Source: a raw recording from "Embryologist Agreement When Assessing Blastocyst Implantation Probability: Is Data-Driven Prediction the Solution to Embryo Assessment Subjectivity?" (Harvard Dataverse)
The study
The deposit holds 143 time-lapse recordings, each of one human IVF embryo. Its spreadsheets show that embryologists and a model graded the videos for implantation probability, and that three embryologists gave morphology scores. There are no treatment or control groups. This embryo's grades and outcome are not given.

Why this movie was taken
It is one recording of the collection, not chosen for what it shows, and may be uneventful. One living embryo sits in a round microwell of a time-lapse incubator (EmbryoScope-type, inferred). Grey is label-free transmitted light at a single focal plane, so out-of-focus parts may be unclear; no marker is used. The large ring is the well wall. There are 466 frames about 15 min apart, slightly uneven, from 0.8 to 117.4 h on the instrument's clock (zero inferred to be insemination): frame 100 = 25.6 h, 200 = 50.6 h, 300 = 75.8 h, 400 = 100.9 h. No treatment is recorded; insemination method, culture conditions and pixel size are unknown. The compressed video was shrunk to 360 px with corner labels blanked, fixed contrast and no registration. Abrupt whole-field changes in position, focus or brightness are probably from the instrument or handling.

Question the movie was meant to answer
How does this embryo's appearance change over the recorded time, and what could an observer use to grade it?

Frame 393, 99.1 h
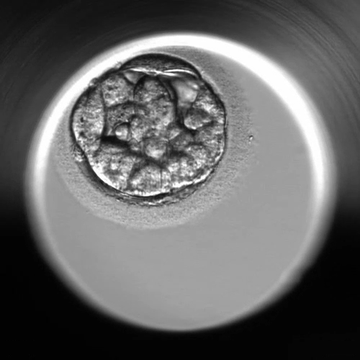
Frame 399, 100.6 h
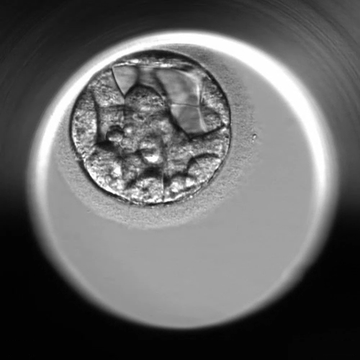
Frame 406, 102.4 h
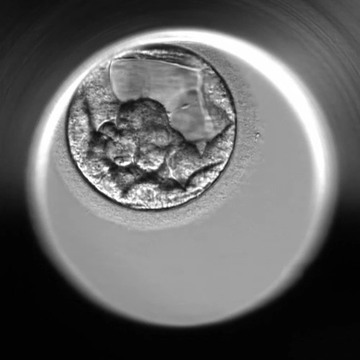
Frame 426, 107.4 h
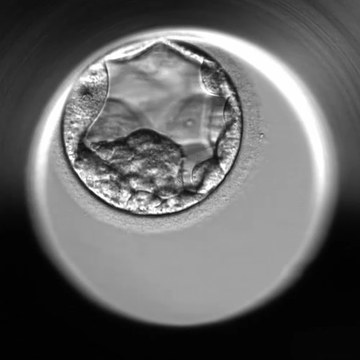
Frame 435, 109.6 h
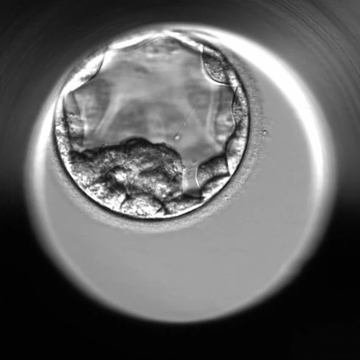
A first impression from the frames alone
A beaded thread in the blastocoel may be one cell bridge lasting about 14 h. Seen: a fine line crosses the right fluid pocket at 100.6 h. At 102.4 h a tilted remnant carries a small dark bead, and at 103.9 h a short strand remains above the mound. A small ring lies in the same part of the cavity at 107.4 h. A bead on a fine oblique line is clear at 109.6 and 110.6 h, and the bead alone remains at 111.1-113.9 h. The notes treat the line, remnant and later strands as separate items and do not mention the bead. Established: human blastocysts can have thin cytoplasmic strings between inner cell mass and trophectoderm, sometimes with vesicle-like swellings. Inference: cavity opening pulled out a persistent cell contact or division bridge, leaving a swelling, midbody remnant or vesicle on it. Continuity across the gaps between sheets is not proven.

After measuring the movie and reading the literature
A bead sliding along a blastocyst's internal string
In one human embryo a fine string crossed the opening cavity, and what is probably a single small bead stayed near or on it for about 12 hours while moving towards the inner cell mass, a known kind of structure with a known kind of moving bead.

Two needed tests cannot be run here or came out weak. There are no focal stacks, so the bead cannot be followed when it leaves focus in frames 431-433. Attachment of the line to the outer wall is not shown: the wall-side segment beat every shifted control line in only 2 of 12 frames, and the inner-mass side in 6 of 11.

What is seen: as the cavity opens, a fine line crosses its right pocket in frames 397-402, beating its control in 5 of 6 frames. At 399 the line is in focus without a bead. At 402-403 a refractile bead appears near the wall end. It was located in 45 of 50 frames from 403 to 452 and seen by eye in one more; two fits snapped to edges and the last is blurred. A thread leaves it up and right in 10 of 10 frames 434-443, above the 95th percentile of random positions, and in none of 445-449.

The bead does not behave as a fixed swelling. Its fraction of the way from inner mass to wall falls from 0.78 to 0.16 in two hours (frames 403-411), beyond a 3-px reading error. A small reversal at 406-408 is within error, so repeated shuttling is not claimed. Corrected for drift, its displacement grows only from 4.9 px at one frame to 13.1 px at 32 frames, when a free walk would reach 28. That favours a tether, although seeds were picked by eye and the cavity is bounded.

The best reading is a cytoplasmic string left by cavity opening, carrying a vesicle-like bead or travelling swelling (about 75%). The first reader's continuity is likely; a midbody on a division bridge is disfavoured (about 10%) but not excluded without markers. The cause of the movement is untested; moving anchors and tilt in a single plane may contribute.

One of three other embryos shows a similar thread with a brief swelling; none shows a long-lived bead. The dataset record does not mention strings; the source paper could not be found. The nearest paper opened, PMC10366360, found strings in 169 of 208 human blastocysts and vesicle-like bodies moving along them. What remains new is a measured history, about 12 h if it is one bead, in one embryo. Averaging or projection did not make it: each frame is one exposure, though compression and the single plane can hide parts of the line.

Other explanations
1) Division bridge with midbody or other fixed swelling (about 10%). Against: no bead on the in-focus line at 399; fractional position falls 0.78 to 0.16. For: 399 may be another line; no marker; no division traced.
2) Free-floating particle passing near strings (about 8%). Against: drift-corrected rms displacement rises only 4.9 to 13.1 px over 32 frames (28 expected for a free walk); steps are 3-5 times below the 17-24 px calculated for a free 3-6 um particle, which should also sink out of focus. Limits: assumes watery fluid and density; tracking seeds were chosen by eye, which favours short steps; the cavity wall also confines. For: no line seen in many frames (420-433, 445-452).
3) Two different beads before and after 431-433 (about 20%, compatible with the main explanation). The about 12 h life would then split into about 7 h and 4 h.
4) Out-of-focus cell edge, dirt or compression (<2%). Against: refractile, moves relative to well and zona. The dark patch near (193,93) in 399-411 is a cell-border notch, not the bead.

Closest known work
Nearest: PMC10366360 (opened). Same: human time-lapse, ICM-mural trophectoderm strings, early formation stretched by blastulation, vesicle-like bodies moving along them (Figure 3 caption, Video S1). Different: the passages read give no residence time or position-along-string measurement for one body. Left as new: only the measured history of one apparent bead in one embryo.
PMC9366165 (opened in passages): strings in 1,002 of 1,267 cycles, linked to pregnancy; describes mouse filopodia crossing the blastocoel; passages read do not follow a bead.
PMC6912163 (abstract only): vesicles secreted at mouse lumen onset; possible bead origin.
Ebner 2020, Eastick 2021/2022 and Salas-Vidal & Lomeli 2004 are cited there; not opened, and may already report bead behaviour over time.

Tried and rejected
Symmetric line test: confounded by bead halo and edges; early frames had too few nulls (0-16). Parallel-shift test on hand-read ends: supports the ICM side in 6 of 11 frames and the wall side in 2 of 12; reported as counting against proof of attachment. Automatic centring failed at 415 and 422. The first report's claim of established two-way motion is withdrawn: the 406-408 reversal is within reading error, and later movement away (417-419) was judged by eye. Drift correction has now been done and changes steps little.
Could data handling produce it? Frames are single exposures with no averaging or projection, every source frame kept. A single focal plane projects depth, so tilt can mimic sliding; shrinking from 500 to 360 px and compression blur the line and can hide it, but would not make a moving refractile bead. Frame excerpting misled only the first reader's gaps, which are now filled.

